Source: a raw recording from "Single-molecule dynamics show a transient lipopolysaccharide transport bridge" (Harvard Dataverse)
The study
The authors label single subunits (LptA, B, C, D or E) of the machine that carries lipopolysaccharide from the inner to the outer membrane, and film them in bacteria (inferred to be live Escherichia coli) by TIRF, which lights only the cell side next to the coverslip.

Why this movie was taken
It is one of many recordings made to track single molecules under different conditions. Grey spots are labelled LptC, the inner-membrane-anchored subunit (tag and dye unknown). Cells carry arabinose-inducible extra wild-type LptC; this is the control without arabinose. No stimulus is recorded. Single panel, no cell outlines: 150 frames, 0.10 s apart, 0 to 15.2 s, the start of a 41 s recording. The view is a spot-rich 30.7 µm crop, 0.080 µm per pixel, lightly smoothed, static background subtracted, fixed contrast (brightest objects saturate), no bleach or drift correction. Spots are diffraction-limited and can vanish by bleaching, blinking or leaving the lit zone; some may be dye on the glass. Brightness and spot counts cannot be compared between movies.

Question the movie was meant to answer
How do labelled LptC molecules move or stay in place when extra LptC is not induced, for comparison with induced cells?

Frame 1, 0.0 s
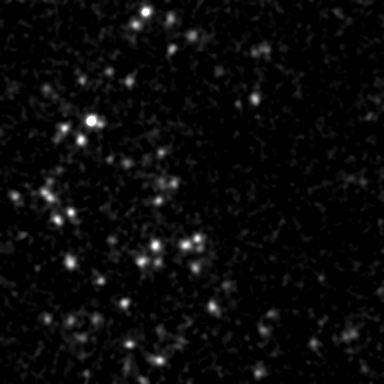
LptC sits in the inner membrane of *E. coli*, held by one transmembrane helix, with its folded domain in the periplasm. From other work, LptB2FG uses ATP to pull lipopolysaccharide out of that membrane and pass it to LptC. LptA then carries it across the periplasm to LptD and LptE, which insert it into the outer membrane. LptC built into such a bridge should be nearly immobile, because it is tied to an outer-membrane protein that hardly moves. LptC free of the bridge, or bound only to LptB2FG, should wander through the fluid inner membrane. Motion is therefore a readout of assembly. Induced wild-type LptC would probably compete with labelled copies for places in the complex; here, without arabinose, that competition should be low, barring leaky expression.

At the start, labelled LptC appears as separate spots, some in groups of three or four within a micrometre or two, probably sharing a cell, though no outlines confirm this. The brightest may hold several molecules, or dye on the glass. Many spots are compact, as expected if LptC moves little during one exposure, while fainter, smeared ones could be mobile or deeper in the lit zone. One frame cannot separate bound from free LptC; the test is which spots keep their place.

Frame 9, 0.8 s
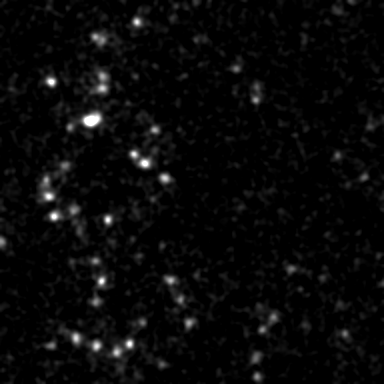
LptC splits into two behaviours: some molecules hold their place while many others come and go. One molecule in the lower-left cluster and another about 5 µm away keep their positions within roughly 0.1 µm at every step, as does the very bright object with its close neighbour. At an assumed free membrane-protein diffusion of about 0.1 µm²/s, 0.8 s should carry LptC about half a micrometre, so these copies are probably tethered, as expected in a bridge to LptD, although dye on the glass would look the same.

Elsewhere, the two central groups thin out from about 0.4 s and are gone by 0.7 s. Bleaching, blinking or diffusion around the cell could each explain that. Another LptC appears faintly at about 0.1 s, sharpens by 0.3 s and then stays put, consistent with capture but also with recovery from a dark state. Compactness at the start was therefore a poor predictor of persistence.

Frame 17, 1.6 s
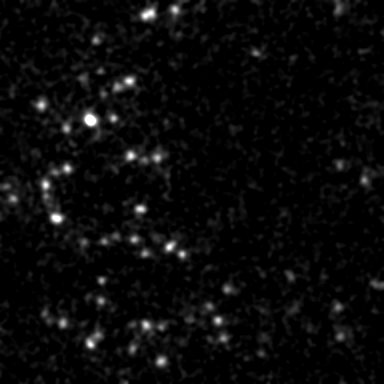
LptC keeps two populations through this interval, and the stationary one grows more convincing. One copy in the arc of spots left of centre stays within about 0.2 µm for the whole 0.8 s, as does one in the isolated column below it. Another, upper member of a close pair, fades at 1.3 to 1.5 s and brightens again at the same place. That is easiest to explain as blinking while held, probably in a bridge to LptD, though dye on the glass remains possible.

A copy a little further from that pair shifts about 0.6 µm between 0.8 and 1.1 s, stays near its new place until 1.3 s, then is lost. If it is one molecule, it was diffusing in the inner membrane and perhaps paused on a partner, but replacement by a neighbour cannot be excluded. Elsewhere, LptC appears at new sites too quickly for synthesis, so molecules are entering the lit zone or leaving dark states.

One correction: the brightest object is not wholly stable, because its fused partner is gone by 1.2 s.

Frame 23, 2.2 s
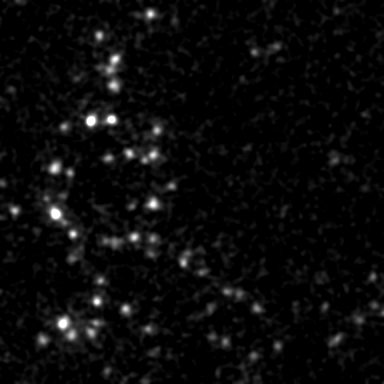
Some LptC copies stay held while neighbours at nearby sites switch on and off. The upper copy in the isolated column keeps its place within about 0.1 µm in every frame, as expected if tethered in a bridge, though dye on the glass would do the same. One in the lower-left cluster stays within about 0.3 µm, a looser hold. The column's lower copy shifts about 0.7 µm from 1.6 to 1.7 s, vanishes at 1.9 s and returns near its 1.8 s place, so it has moved or been replaced. The copy beside the brightest object disappears at 1.7 s, returns nearby and brightens through 2.1 s.

The sharpest event comes last: at the lower end of the left-hand arc, a faint site becomes one of the brightest in the field between 2.1 and 2.2 s. One step suggests a single bright emitter recovering from a dark state or arriving, not a gradual build-up of LptC.

Near the centre, LptC seems to jump 1 µm, but both sites are occupied from 1.8 to 2.0 s before the first fades: two molecules, not one hop.

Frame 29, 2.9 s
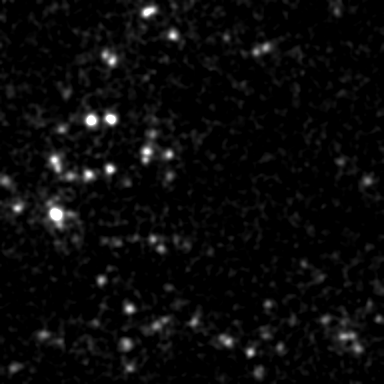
LptC's clearest hold so far is the copy that switched on in the left-hand arc at 2.2 s: it stays within about 0.1 µm and very bright through 2.9 s, when free diffusion at the assumed rate would typically carry it about half a micrometre. A bridge to LptD could anchor it, although its unusual brightness also allows an aggregate or dye on the glass.

Other held copies are lost, probably because their fluorescence ends. The lower copy in the isolated column stays within about 0.1 µm until 2.4 s, then is absent from 2.6 s onward with no outward track. That suits bleaching or a dark state, though fast escape would also fit. Visible dwell time is thus only a lower limit on bridge residence. The bright lower-left copy fades at 2.7 s, returns at the same place at 2.8 s and is gone at 2.9 s, again suggesting blinking while tethered.

The bright pair about 1.6 µm apart neither moves nor goes dark; several molecules or dye on the glass could explain this too. Just above it, LptC changes sites within about 2 µm almost every frame. These could be free molecules diffusing in one cell, but they are too crowded to link.

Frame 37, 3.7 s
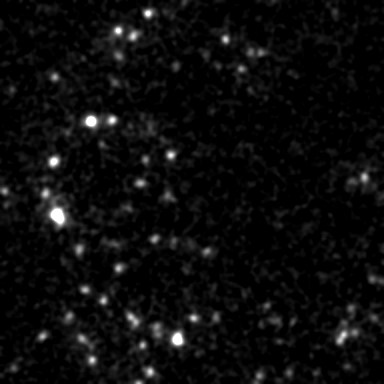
LptC now gives its best signs of free movement, beside copies that stay held until their signal ends. Near the bottom cluster, one copy shifts in successive steps of up to about 0.6 µm, ending roughly 2 µm away by 3.7 s. If it is one molecule, it is probably diffusing in the inner membrane, outside a bridge. But it dims at 3.4 s, ends much brighter, and its starting site is reoccupied by 3.6 s, so successive molecules could mimic a track. A cleaner case lies about 2.4 µm beside the column's lower site: a copy visible in every frame moves about 0.7 µm the same way from 2.9 to 3.7 s, in steps of up to 0.4 µm, as a slowly diffusing LptC would.

The arc's bright copy instead keeps its place within about 0.1 µm throughout. So does the column's upper copy, which fades and is gone by 3.6 s: probably lost signal rather than release.

I called the bright pair steady, but its right-hand member dims strongly by 3.6 s and partly recovers in place. That suggests blinking of a few dyes, on held LptC or on glass.

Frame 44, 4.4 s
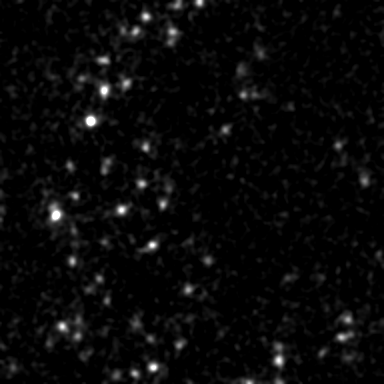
Some LptC copies stay held this time, and one 3.7 s case for free movement weakens. The bright copy at the bottom, probably the end of that track, separates by 4.1 s into two sites about 0.7 µm apart, after only the upper one shows at 3.9 s. At least two molecules therefore contributed, and their switching could imitate both motion and the brightness gain. The lower keeps its place through 4.4 s.

The arc's bright copy, fixed since 2.2 s, has still moved only about 0.1 µm by 4.4 s while fading slightly, the longest hold by a newly lit copy so far.

Below the centre, two LptC copies about 1 µm apart brighten at 4.1 s at sites already faintly occupied. The right one stays within about 0.3 µm until it fades, perhaps loosely tethered; the left creeps about 0.5 µm by 4.4 s, perhaps slowly diffusing. Another appears at 3.9 s and then stays local, consistent with capture or dark-state recovery.

The bright pair loses its right-hand member by 3.9 s while the left stays fixed and dims only slightly.

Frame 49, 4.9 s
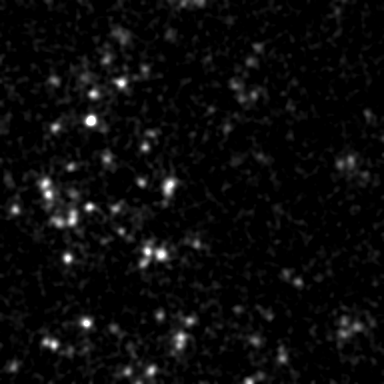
LptC's most informative hold ends here: the bright copy in the left-hand arc, kept within about 0.15 µm since 2.2 s, loses most of its signal in one frame between 4.4 and 4.5 s. One step on and one step off suit a single bright emitter bleaching or going dark while tethered, or leaving abruptly. A faint curved streak along the arc remains; mobile LptC could blur this way, but several dim molecules would look similar.

Other copies settle and hold. In the lower left, one brightens at 4.7 s where a faint, blurred copy showed at 4.6 s, then stays within about 0.1 µm through 4.9 s. That fits capture into a bridge, but also dark-state recovery. Above it, another shifts about 0.4 µm by 4.6 s and then barely moves, perhaps a mobile copy becoming tethered, though three later frames cannot prove it.

About 1.5 µm beside the steadiest bright spot, LptC lights up from 4.5 to 4.7 s at nearly one place, then almost vanishes. If this is the bright pair's right-hand member, its earlier loss was reversible: more probably blinking while held, on the bridge or on glass, than release.

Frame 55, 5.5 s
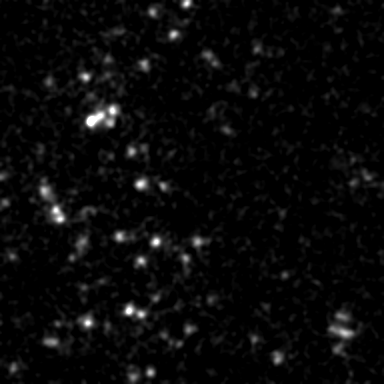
LptC gives another clear sign of being held while its dye blinks. One lower-left copy stays within about 0.1 µm until 5.2 s, is lost at 5.3 s, returns faintly at the same place at 5.4 s and is bright again by 5.5 s. A freely diffusing molecule would rarely come back so exactly, so this one is probably tethered in a bridge, although blinking dye on the glass would look the same.

Nearby, two LptC copies about 1 µm apart appear abruptly at 5.4 s and both hold within about 0.2 µm at 5.5 s. Simultaneous capture is possible, but so is dark-state recovery. In the left-hand arc, one bright site resolves into two at 5.2 s; the lower copy then stays put while the upper shifts about 0.4 µm, perhaps more loosely held.

Beside the unmoving brightest object, up to three copies accumulate within 2 µm from 5.1 s, changing sites between frames. Some may be mobile, but crowding prevents linking them.

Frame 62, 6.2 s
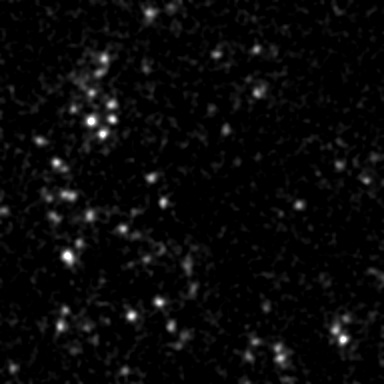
LptC again includes copies that settle and then hold, and this interval has one of the better candidates for capture. In the row below and left of centre, one copy shifts about 0.6 µm from 5.5 to 5.7 s, then stays within about 0.1 µm through 6.2 s. A mobile molecule joining a bridge would do this, but so would one dye going dark as a tethered neighbour lights up. Further down, another copy stays within about 0.2 µm from 5.6 to 6.2 s while its signal fluctuates, as a tethered LptC should.

The arc's lower copy holds until 6.0 s, then drops sharply at 6.1 s, probably through bleaching or blinking. Its upper companion is lost after 5.7 s, and a different site beside it is occupied at 5.9 and 6.0 s. Below the arc, a faint site occupied since 5.5 s brightens abruptly at 6.0 s, about 0.3 µm away; a second LptC arriving or a dye recovering could explain this.

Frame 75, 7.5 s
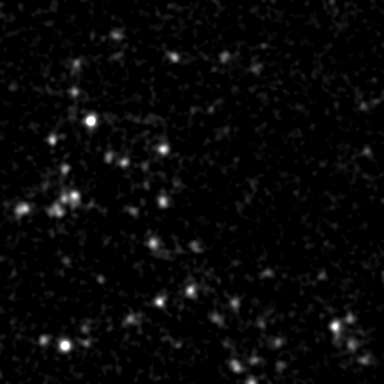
LptC gives its firmest evidence of tethering so far: one copy in the row below and left of centre stays within about 0.1 µm in every sampled frame from 6.2 to 7.5 s. At the diffusion rate assumed earlier, a free copy would typically travel about 0.7 µm, so a bridge is the likely anchor, although dye on the glass would also stay. It is not typical: of the copies followed for at least half a second here, only about a third stay within 0.15 µm. Another copy, about 8 µm above it, keeps within about 0.4 µm, dims strongly at 7.3 s and returns by 7.5 s, perhaps blinking while loosely held.

Other holds are brief. Two LptC copies about 2 µm apart light up within 0.1 s of each other by 6.6 s, stay put to 6.9 s and are lost by 7.0 s, through release, bleaching or blinking. The copies gathered beside the unmoving brightest object are gone by 7.1 s, so that cluster was transient.

At the lower left, LptC seems to hop 1.7 µm between 7.3 and 7.5 s, but both sites are already occupied at 7.1 s; their relative brightness switches instead.

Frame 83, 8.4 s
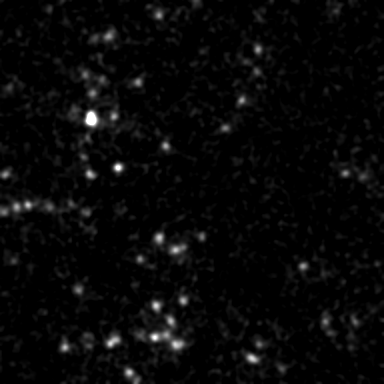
LptC again lights up and then holds. Below and left of centre, a faint copy at 7.9 s strengthens to a peak at 8.1 s and fades by 8.4 s, staying within about 0.3 µm throughout. That suggests a tethered molecule with changing fluorescence; capture of an arriving LptC is also possible. Its upper neighbour stays within about 0.4 µm from 7.9 s.

The bright lower-left copy, fixed until 7.7 s, is absent by 7.9 s, and a dimmer signal returns within about 0.2 µm at 8.3 s. Blinking while held fits best, but a second LptC could have filled the same site.

A copy in the lower row stays within about 0.1 µm until 7.9 s, then dims and ends about 0.4 µm away. If this is the one I called firmest at 7.5 s, its tether is looser than I implied, or the molecule was replaced. Near it, at least four LptC copies gather within 3 µm by 8.3 s, too crowded to link.

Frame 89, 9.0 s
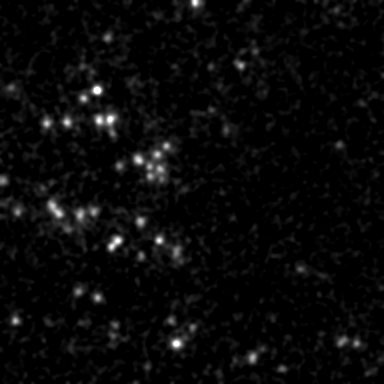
LptC copies light up side by side at fixed sites rather than travelling to them. One group below and beside the former brightest object grows from one clear copy at 8.4 s to two at 8.5 s and about seven by 9.0 s, within about 3 µm. The first two stay within about 0.1 µm, and no track is seen entering. Dark-state recovery at sites already holding LptC would do this; free copies arriving and being captured, or a cell settling closer to the glass, could too.

About 3 µm away, another LptC stays within about 0.2 µm throughout and fades in place by 9.0 s, suggesting a tether outlasting its dye. Elsewhere, one copy holds from 8.5 to 8.7 s, dims and shifts about 1 µm by 8.9 s, perhaps release and diffusion, though replacement is possible.

The brightest object all but vanishes within 0.1 s. That weakens my idea of several independently bleaching dyes; one bright emitter or a detaching aggregate fits better.

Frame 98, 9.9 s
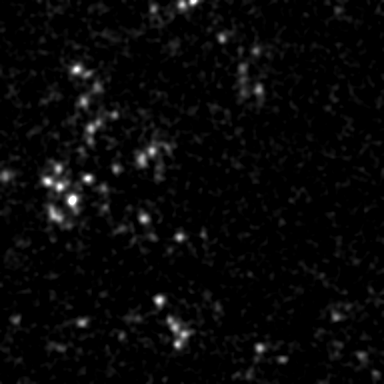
LptC is mixed here: about half of the copies that can be followed stay local while their signal switches, and several others move. Below and left of centre, a bright copy creeps about 0.7 µm in small, same-direction steps from 9.2 to 9.6 s, then dims and is lost by 9.9 s. Its distance suits free inner-membrane diffusion at the rate assumed earlier. It stays visible throughout, so this is better evidence than the earlier jumps, although a close neighbour at 9.0 s leaves substitution possible.

By contrast, the left copy of the bright upper pair keeps within about 0.2 µm from 9.0 to 9.8 s, even while dimming at 9.4 s, then is lost. That fits blinking while tethered, probably in a bridge, or dye on glass.

The seven-copy group beside the former brightest object thins, but two of its sites remain fixed within about 0.2 µm while fluctuating, favouring blinking of held LptC there. In the lower-left cluster, several copies light up close together by 9.9 s, through recovery or arrivals too crowded to link.

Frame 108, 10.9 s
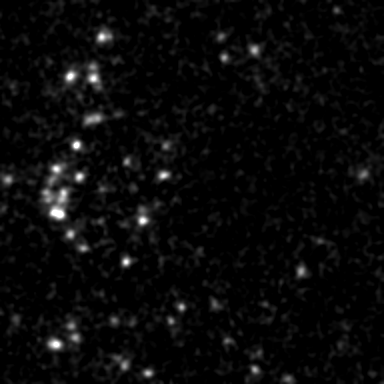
Held LptC and mobile LptC share this interval. One copy below and left of centre stays within about 0.1 µm in every sampled frame from 9.9 to 10.9 s, when free diffusion at the assumed rate would typically carry it about 0.6 µm. That suits a bridge to LptD, or dye on the glass. Below it, another copy instead creeps about 1 µm one way from 9.8 to 10.8 s, in steps of at most 0.3 µm and without going dark until the end, as LptC free of the bridge should; this is the most continuous movement so far. Among all copies followed, widely wandering traces slightly outnumber tightly held ones.

Another LptC, at the bottom left, dims at 10.7 s and is bright again in place by 10.9 s, like blinking while tethered. One above the lower-left cluster lights up by 10.6 s and then does not move, consistent with capture or dark-state recovery. Another, nearer the centre, keeps its place from 10.4 to 10.7 s as it brightens, then is lost.

In the pair above them, the right copy peaks and fades in place, whereas the left shifts about 0.6 µm by 10.6 s and becomes elongated. It may be mobile LptC, or two molecules side by side.

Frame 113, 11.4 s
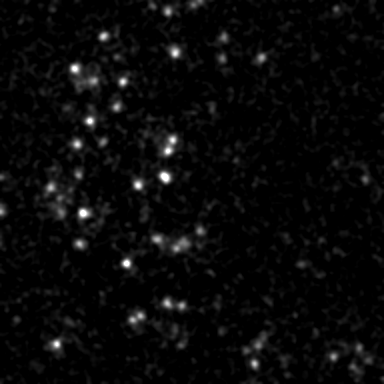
Held LptC copies outnumber convincing movers in this short stretch: about half of those followed stay within 0.15 µm. Below and left of centre, one copy stays within about 0.1 µm in every frame, while one in the upper left, about 10 µm away, and one near the centre stay within about 0.2 µm. At the diffusion rate assumed earlier, free LptC would typically travel about 0.45 µm, so these are probably bridge-bound, or dye on glass. The bottom-left copy dims and brightens again in place, as before.

Another copy holds until 11.3 s, then is lost in one frame. The nearest new bright site is almost 3 µm away, too far for inner-membrane diffusion in 0.1 s, so bleaching or a dark state is more likely than escape. In the upper left, LptC lights up at 11.0 s, stays within about 0.3 µm while strengthening to 11.3 s, then drops sharply: brief capture or blinking.

Its elongated neighbour, which I called possibly mobile, separates at 11.0 s into two maxima, and one then stays put; two molecules now seem likelier.

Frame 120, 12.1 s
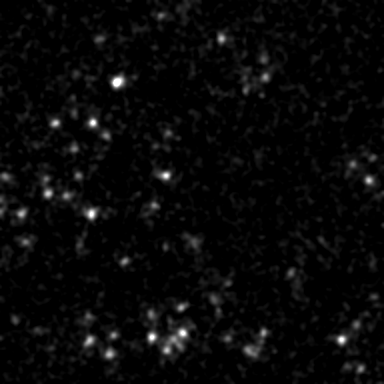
Some LptC copies appear to stay anchored while their dyes go dark, but they are a minority: among copies followed, widely wandering traces outnumber tightly held ones. The bright one near the centre dims at 11.6 s, is lost at 11.8 s, returns faintly by 12.0 s, and at 12.1 s is bright again within about 0.1 µm of its old place. A copy below and left of centre falls to about a third of its signal by 11.8 s and then settles at about half, without leaving its place. Blinking in a bridge would do this, as would loss of one of two dyes at one site; refilling of the same bridge by another LptC, or dye on the glass, remains possible.

A bright lower-left copy is lost by 11.6 s, but the signal returning at 11.8 s sits about 0.6 µm away, so replacement or movement is likelier there. In the upper left, LptC shifts about 0.5 µm by 11.8 s, then holds and brightens. Capture is possible, but its elongation at 12.0 s suggests a second molecule. An apparent 1.7 µm hop nearby is not motion, because both sites are occupied at 12.0 s.

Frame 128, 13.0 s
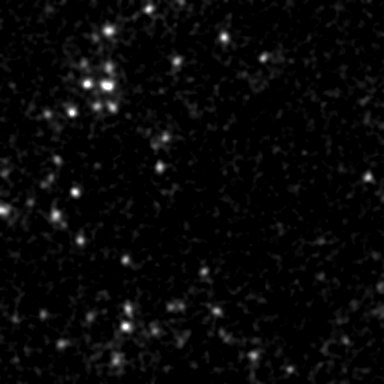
LptC is again split between anchored and wandering copies, in about equal numbers. The one below and left of centre stays within about 0.1 µm in every sampled frame, and another in the left-hand arc does so from 12.5 to 13.0 s as it brightens. A bridge to LptD would hold them, though dye on the glass remains possible.

In the upper left, a bright LptC copy dims at 12.4 s, brightens strongly by 12.9 s and ends about 0.8 µm from its start, while a neighbour creeps about 0.6 µm the opposite way by 12.6 s. Opposed motion argues against a shift of the whole sample. Either both are slowly mobile or neighbouring molecules are substituting; the bright one's elongation at 13.0 s favours substitution there. About seven copies surround it by then, some at sites faintly occupied at 12.9 s, so dark-state recovery or arrival could explain the crowding.

One correction: the central copy I read as one blinking molecule may have been several, because two sites about 1 µm apart are resolved there by 12.5 s.

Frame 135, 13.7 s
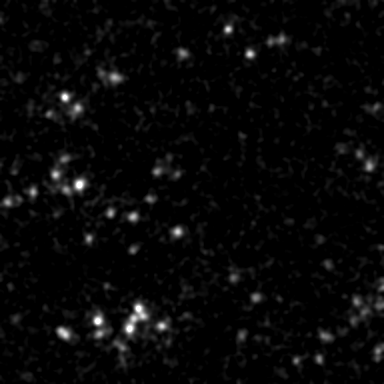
LptC's apparent motion is now mostly the whole sample moving. Copies more than 20 µm apart, far beyond a single cell, shift about 0.6 to 1.1 µm the same way in small steps, fastest between 13.0 and 13.3 s. That is probably stage or sample drift, so a shared shift is no evidence of LptC diffusion. With it removed, fewer than half of the followed copies stay within 0.15 µm, so held and wandering LptC are still mixed. The upper-left bright pair moves with the sample but stays about 1.5 µm apart, within 0.2 µm, until 13.3 s. This suggests both are tethered, although dye on the glass would drift too. The left copy is then nearly lost by 13.5 s, and the right one fades by 13.7 s after elongating, so several molecules may share its site.

In the left-hand arc, LptC resolves into two close sites. The right copy dims at 13.6 s and is bright again by 13.7 s within about 0.2 µm, as blinking while held would produce. Near the centre, a faint copy at 13.5 s brightens locally by 13.7 s: dark-state recovery or capture. The lower-left cluster lights up abruptly and is too crowded to link.

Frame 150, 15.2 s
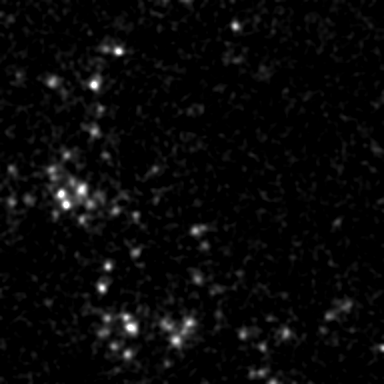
LptC ends this stretch with held and mobile copies side by side. The shared shift adds only about 0.2 µm more, so staying in place is meaningful again. In the lower-left cluster, the right-hand copy stays within about 0.2 µm in every sampled frame from 13.7 to 14.9 s, when free diffusion at the assumed rate would typically carry it about 0.7 µm; by 15.2 s it has dimmed sharply or been lost. A bridge to LptD probably held it, though dye on the glass would look the same. The left-hand copy vanishes at 14.7 s and returns within about 0.3 µm by 14.9 s, like blinking while tethered. Above the cluster, LptC brightens at 14.7 s at a faintly occupied site and stays within about 0.1 µm: dark-state recovery or capture.

One copy nearer the centre shifts about 1 µm by 14.5 s, disappears at 14.7 s and returns at its new place. Diffusion then capture is possible, but so is substitution. The left-hand arc crowds to about ten copies, too dense to link. Overall, about a third of the followed copies stay within 0.15 µm here; the rest wander more, so held LptC is conspicuous rather than dominant.

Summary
In *E. coli*, LptC is anchored in the inner membrane and, from other work, takes lipopolysaccharide from LptB2FG and passes it to LptA. A complete bridge to LptD and LptE should hold LptC nearly still; unbridged LptC should diffuse. Another inner-membrane protein, TolA, loses mobility when coupled to an outer-membrane protein (PMC5852019), and TatA diffuses at about 0.13 µm²/s (PMC4276291). Before the sample shifted, LptC showed both behaviours. In spot-rich, probably cell-covered areas, about a fifth of traces stayed as still for five frames as isolated dye-like spots (within 0.12 µm), while about half spread beyond 0.2 µm. Clear holds came at 2.2–4.4, 6.2–7.5 and 9.9–10.9 s; the first switched on and off in single steps. Some copies vanished and returned at one site (5.3–5.5 s). The most continuous mover crept about 1 µm at 9.8–10.8 s, another 0.7 µm at 9.2–9.6 s, but several apparent hops were two neighbours. Groups were repeatedly repopulated, with a burst at 8.5–9.0 s and about ten copies in the left-hand arc at 15.2 s. The whole sample shifted about 0.7 µm at 13.0–13.7 s.

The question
Partly answered. Without induced extra LptC, a minority of followed copies hold still and most wander. The wandering is about what free diffusion near 0.1 µm²/s would give and more than blinking of fixed molecules alone would mimic. Long holds are still real: 51 of 164 longer traces in spot-rich areas stayed within about 0.16 µm for 0.7 s or more, against about 10 expected if all diffused at that rate; slower diffusion, near 0.05 µm²/s, would give almost as many. Bridge attachment is therefore probable but not shown. Five very still sites lie where almost no other LptC appears, including the isolated column's upper copy, so some dye is probably on the glass. Dye loss makes holding times lower limits, fast copies are under-counted, and the bound fraction cannot be given. Whether extra LptC displaces labelled copies needs the induced recordings analysed identically.

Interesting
1. LptC lights up in groups: two copies together at 5.4 s and at 6.5–6.6 s, about seven by 9.0 s. This could mean clustered bridges, synchronous recovery, or a cell settling closer to the glass. Confidence in the grouping is moderate, in its cause low. Test with cell outlines, a fixed membrane marker for height, and comparison with randomly placed sites.

2. Some copies hold, then creep or shift (8.5–8.9 s), while others shift, then hold (5.5–6.2 s). These could be bridge release and capture, or neighbours substituting. Confidence is low. Test with sparser labelling, a long-lived dye, two-colour LptC–LptD imaging, and LptC mutants that cannot bind LptA.

3. Two very bright objects were fixed and ended in single steps: one from the start until 8.4–8.5 s, one in the arc from 2.2 to 4.4–4.5 s. Each could be an aggregate leaving or one unusually bright emitter, on cell or glass. The steps are clear, the identities are not. Test with unlabelled cells, cell-free coverslips and single-dye brightness calibration.

